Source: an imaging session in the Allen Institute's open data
# Who fires, and when: a wandering eye and a vanishing image in the upper layers of visual cortex

A mouse sees the same photograph about six hundred times in an hour. A typical cell that responds to this photograph answers one showing in ten, which looks like noise. In this patch of primary visual cortex, some of that noise seems to have a plain cause. The eye keeps slipping sideways, and each resting place hands the picture to a partly different set of cells. Eye position predicted single responses better than running, pupil size or a change of image did.

The second surprise is how much happens after the picture has gone. While images were being flashed, 44% of all activity events began more than 30 ms into the grey between them, two thirds of these in one brief volley. The most reliable cell in the field answered its best image only when it disappeared. Responses to appearance faded with repetition, but in the resting mouse responses to disappearance grew modestly.

## The circuit and the experiment

Excitatory cells of layer 2/3 combine input from layer 4, from their neighbours and from higher areas, and pass the result on to the rest of the cortex. Each looks at a small part of the retinal image, and local inhibition keeps most of them quiet most of the time. Here 158 of them, those active enough to be detected, were imaged 175 µm below the surface, 31 times a second, in a 134-day-old female mouse expressing the calcium indicator GCaMP6f.

The mouse had been trained to lick when a flashed image changed. On this day the spout was withdrawn and she only watched. The eight photographs were not the ones she had trained on, and she had met them in just two earlier sessions. Each flash lasted 250 ms and was followed by 500 ms of grey. One image repeated, typically 11 times, before another took over. The hour held 4,617 flashes, 352 changes and 187 skipped flashes. Five minutes of grey came before and after, and a short film closed the session.

She ran in 142 short bouts, typically 6 s long, which covered 22% of the flashes. Image changes altered neither her speed nor her pupil.

An "event" below is a sharp rise in a cell's calcium signal. Events probably reflect bursts, because imaging of this kind misses most isolated spikes (Huang et al., eLife, 2021). All numbers come from this one session. The mechanisms are interpretations.

## 1. About four of the 158 cells fire for each flash

An average flash was followed by events in 3.8 of the 158 cells, or 2.4%, against 1.4 cells when the flash was skipped. The median cell produced 0.9 events a minute. A typical event raised fluorescence by 43% and decayed in about 0.23 s, while the largest hundredth exceeded 360%. Sixteen cells supplied 56% of all activity, counted as summed event size.

Most cells, 116, distinguished among the images. Of these, 77 answered their best image on more than 4% of flashes, and they are the "responsive cells" below. On held-out trials the median one answered 10% of flashes of its best image and 3% of its second best. Only eight cells answered more than half the time. Even so, the list of cells that fired identified the image on 79% of single flashes, where chance is 12.5%.

One cell stood apart. It fired after 617 of the 621 flashes of one photograph, about 80 ms after the picture vanished, and after about half the flashes of two others. It alone supplied 22% of all activity, yet it produced no event in the opening five minutes of grey.

The quiet cells were not simply unable to respond. The film drove repeatable activity in 22 of the 81 weak or silent cells, about as often as in the responsive ones (21 of 77). Sparseness here probably reflects a high firing threshold and narrow tuning, which eight pictures seldom happen to satisfy.

## 2. Cells fire in a sequence that outlasts the flash

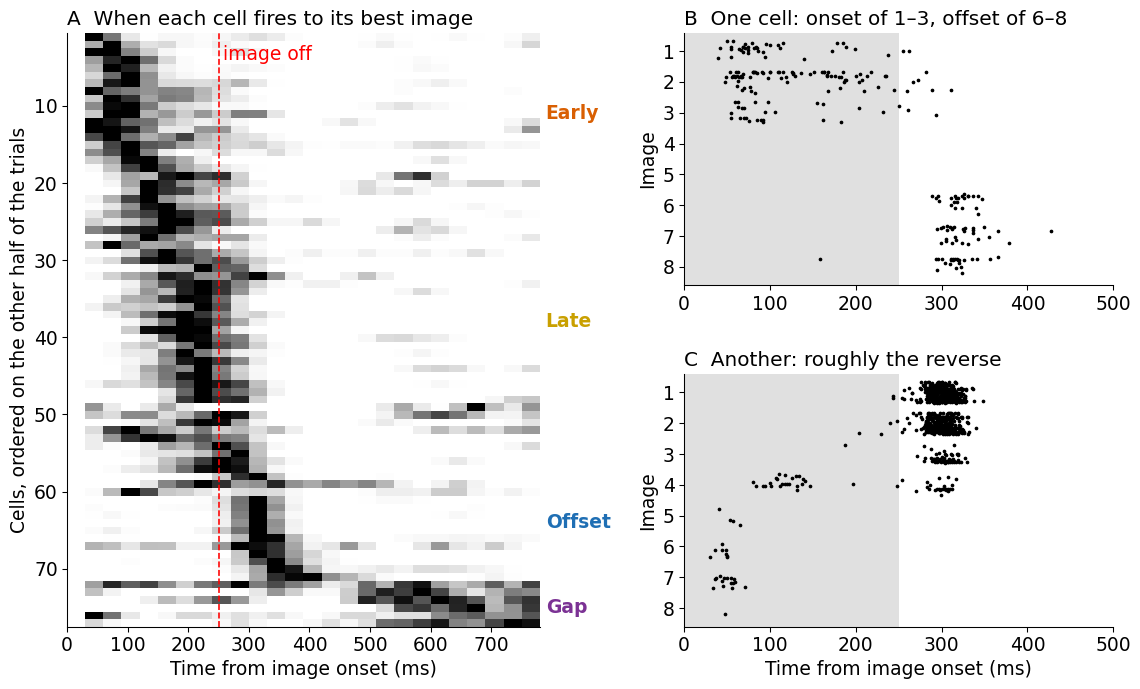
Each responsive cell answered its best image at a characteristic time (panel A, where darker means more events). Twenty early cells fired at a median of 104 ms after the image appeared. Thirty-eight late cells followed at 211 ms. Thirteen offset cells fired at 321 ms, about 70 ms after the image disappeared. Five gap cells fired near 620 ms, well into the grey. One cell had no fixed time.

Early and late cells form a continuum, whereas the offset cells make a distinct volley. The middle half of an offset cell's events typically fell within 28 ms, about the limit of the measurement, against 80 ms for an early cell. The order held between independent halves of the trials (rank correlation 0.90, median difference 9 ms). Two cells answering the same flash kept their usual order 78% of the time. Neither timing nor image preference was clustered in the tissue.

The offset volley was as informative as the first response. Events in the early, late and offset periods identified the image on 52%, 49% and 52% of flashes. Without the exceptional cell, the offset figure was still 45%. Areas downstream could therefore receive three successive reports of a picture, carried largely by different cells, although in this small sample only one flash in five drew events in all three periods.

Early cells probably receive input strong enough to cross threshold at once. Late cells may need to accumulate weaker input, or to wait for the first wave of inhibition to subside. The order does not show that one group drives the next.

## 3. In a few cells, one picture's departure acts like another's arrival

Timing was partly a fixed trait. Among 49 cells with enough responses to a second image, 71% fell in the same timing group for both, where chance gives about a third. But 17 cells had both a prompt onset response and an offset response. In ten of them the two were evoked by entirely different images. Chance alone would give about 12 for cells that answer so few pictures, so as a group their onset and offset preferences looked unrelated rather than opposite.

The two most orderly cases are in panels B and C above, where each dot is an event and shading marks the image. One cell fired when any of three pictures appeared and when any of three others disappeared, on 3 to 8% of flashes in each case. The second cell did roughly the reverse, with the same two sets of pictures, though its onset responses were rare.

These two behave as the classical receptive field predicts for a cell that prefers one sign of contrast. If a picture darkens the cell's patch of the visual field, the return to grey brightens it. Removing a dark patch then resembles presenting a bright one. The short, precise delay of the offset volley fits such direct sensory drive, so no memory or surprise signal is needed. Receptive fields were not mapped here, and the explanation remains an inference from chosen examples.

## 4. Eye position selects which cells answer

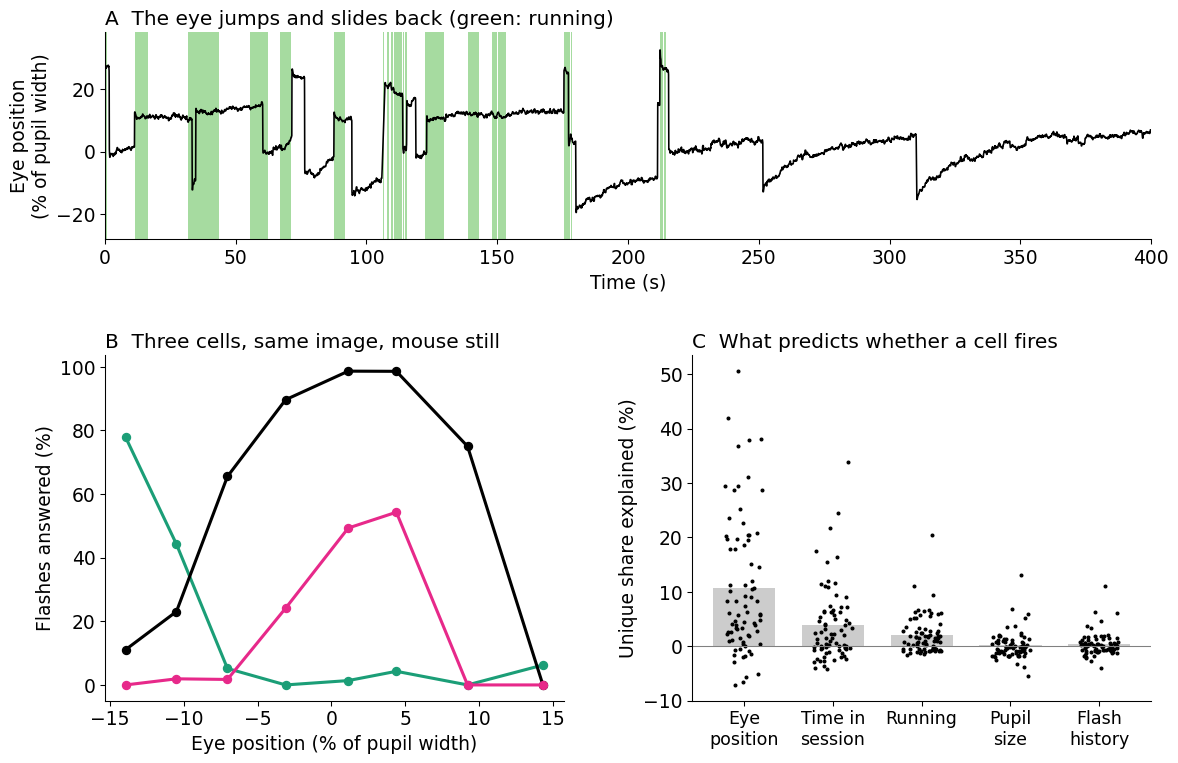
The eye jumped sideways, often around running bouts, and in quiet periods slid back over tens of seconds (panel A). The movements were modest. The central 80% of positions spanned about a quarter of the pupil's width.

That was enough to switch cells on and off. Panel B shows three of the clearest cells viewing the same image while the mouse stood still. One answered 99% of flashes at central eye positions and 11% or fewer at the two ends of the plotted range, though it fired again in a few excursions further out. Another was almost silent at the centre and answered most flashes at one end.

Eye position mattered in 51 of the 77 responsive cells after allowing for running, pupil size, time in the session and flash history. Running mattered in 29 and pupil size in only a handful, where chance would give about one. Eye position was the strongest predictor in 47 cells. On held-out trials it uniquely explained an average of 11% of the uncertainty about whether a cell would fire, against 4% for time in the session, 2% for running and almost nothing for pupil size (panel C). All the factors together explained 20%, so most of the variability remains unexplained.

In the still mouse, cells answered 23% of held-out flashes in their best quarter of eye positions and 10% in their worst. The contrast nearly vanished when the eye record was shifted in time (17% and 16%) or replaced by movement of the brain (18% and 16%).

The effect does not behave like arousal. Different cells preferred different positions, and the number of cells firing per flash varied only from 2.7 to 3.4 across positions. A cell's preferred position for one image also said little about its preferred position for another (median correlation 0.11 in 32 cells). The likely cause is simply that the eye slides edges and patches into and out of small receptive fields.

An area reading these cells would have to allow for this. A readout trained at one end of the eye's range identified 72% of images there, but only 55% at the other end. One trained on all positions managed 69% at the ends. Early cells were the most sensitive: eye position explained a median of about 15% for them and 2% for offset cells, although six of the 13 offset cells were affected. One guess is that many offset cells respond to broad patches of light and dark that survive a small shift.

A preprint on marmoset visual cortex likewise traces most response variability to small eye movements ("Active sensing explains cortical variability and improves visual information", bioRxiv, 2026). This session shows a weaker version of the effect in an animal without a fovea.

## 5. Repetition weakens the response to arrival but not to departure

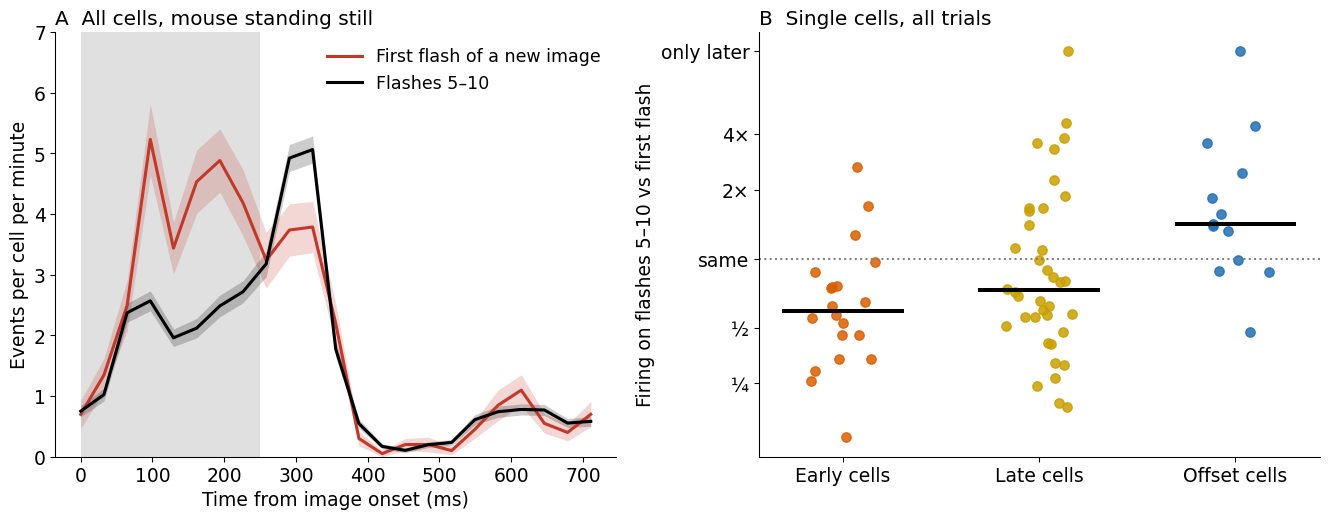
By the fifth to tenth flash of an image, the population produced 32% fewer events during the picture than on the first flash (95% interval 25 to 39%). Seventeen of the 20 early cells declined, to a median of 0.6 times their first response (panel B). Late cells were mixed. Fading of this kind is standard, and it makes a change stand out even when no reward depends on it.

The offset volley did not fade. It grew by 17% over all trials, and by 27% when the mouse stood still (interval 10 to 48%). Nine of the 13 offset cells increased, and the group's median rose to 1.4 times its first response. The growth survived removal of the exceptional cell, but it depends on how events are counted and was dependable only in offset cells of the still mouse. In that state, the disappearance of a repeated image produced about twice the peak event rate of its appearance (panel A). The longer response during the picture still held more events, 1.6 per flash against 1.0.

A skipped flash partly reset the fading. On the next flash, events during the image rose by 34%, while offset events did not reliably change. The picture was the same as before, so a longer rest was enough to restore much of the onset response.

Depression of recently used input synapses would explain the fading and its recovery. The growth at offset needs something more. A guess is that a weaker onset response recruits less inhibition, leaving the offset cells freer to fire 200 ms later, though the skipped flashes gave no clear sign of such a trade.

Two observations limit this finding. During running, the onset response also faded but no growth was detectable at offset (1.05 times the first value, interval 0.82 to 1.37), in a sample too small to show that the two states differ. And the neuropil, the surrounding mesh of axons and dendrites, showed the fading without the growth.

## 6. Running favours the picture's arrival

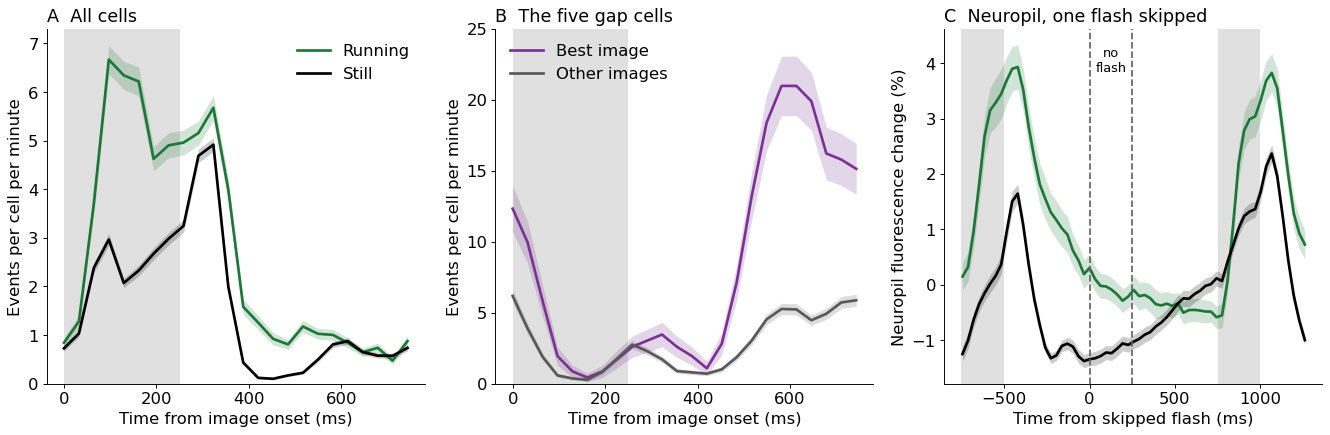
Running doubled the number of cells answering a flash, from 2.8 to 5.5, for the same image, eye position and half of the session. It also changed the shape of the response (panel A). Events during the image rose 2.4-fold and offset events only 1.5-fold. The population therefore peaked near 100 ms in the running mouse and near 320 ms in the still one. Late cells fired about 25 ms sooner during running, while early cells kept their timing.

Of the 29 cells with a clear running effect, 28 were enhanced. Thirteen responsive cells at first seemed to lose more than half their response during running, but only about half of them did so at matched eye positions. Some apparent suppression by running is thus probably a shift of gaze.

On a blank screen, running had no consistent effect. It raised the average cell from 0.3 to 0.5 events a minute in the opening grey, and lowered it from 0.9 to 0.6 in the closing grey. Running thus seems mainly to amplify visual drive rather than supply drive of its own. Earlier work also found that the effect of locomotion depends on visual context, and that it involves several classes of interneuron (Pakan et al., eLife, 2016; Dipoppa et al., Neuron, 2018). A higher gain would bring slowly rising inputs to threshold sooner, which could explain why the late cells moved forward.

## 7. At rest a near-silence follows each flash, and a few cells fire late in the gap

In the still mouse, events almost ceased 150 to 250 ms after the image vanished. Cells averaged 0.13 events a minute in this window, against 0.82 at the same moment when the flash had been skipped. In the running mouse the pause was absent, and the rate stayed at 1.0 (panel A above).

Four cells were clearly suppressed by the flashes. They produced 1.8 events a minute during and just after an image, against 10 when it was skipped. This count is a lower bound, because suppression is invisible in a cell that rarely fires.

Three of the four were gap cells, which began firing about 250 ms into the grey and stopped when the next image arrived (panel B). The gap cells carried a trace of the preceding picture. On held-out trials they produced 17 events a minute after their best image and five after the others. They already produced 11 after its first flash, so they needed no run of repeats. Across the population, events in the second half of the grey interval identified the preceding image on 20% of flashes, against 11 to 13% with shuffled labels.

The gap cells did not need the population's pause. They fired twice as often during running, when there was none (9.3 against 4.7 events a minute), although one of the five fired almost only at rest. They may be rebounding from inhibition of their own, or responding to an afterimage.

A skipped flash produced no burst. Only four cells fired more during it than in an ordinary gap. In the still mouse, activity instead crept upward. Neuropil fluorescence rose by 1.2% (panel C), and the event rate went from 0.7 to 1.0 a minute. In the 36 flashes skipped during running, the neuropil signal kept falling.

A rise before an expected image could be read as anticipation. Inhibitory VIP cells do ramp up in this task, although mainly with familiar images, and such ramps are rare in excitatory cells (Garrett et al., eLife, 2020). The simpler reading here is recovery. The ramp appeared only in the state that also showed the pause, as expected if each flash leaves inhibition that slowly wears off. Inhibitory cells were not recorded, so this and the rebound are both guesses.

## How far this goes

This is one field in one mouse, and the offset and gap groups are small. Without a matching session with familiar images or rewards, none of the effects can be credited to novelty or to passive viewing.

Individual cells also changed over the hour. Forty of the 77 responsive cells differed more than twofold between its halves, some upward and some downward, and the population showed no overall decline. The tissue slid sideways by about two cell widths and may also have shifted in focus, so these slow changes are not evidence of learning. The effects of eye position, repetition and running held when time in the session was accounted for.

The session suggests that these cells report local changes on the retina more than they report a photograph as such. Eye position strongly influences which cells receive a suitable change. Repetition and running then tilt the balance between the picture's arrival and its departure.

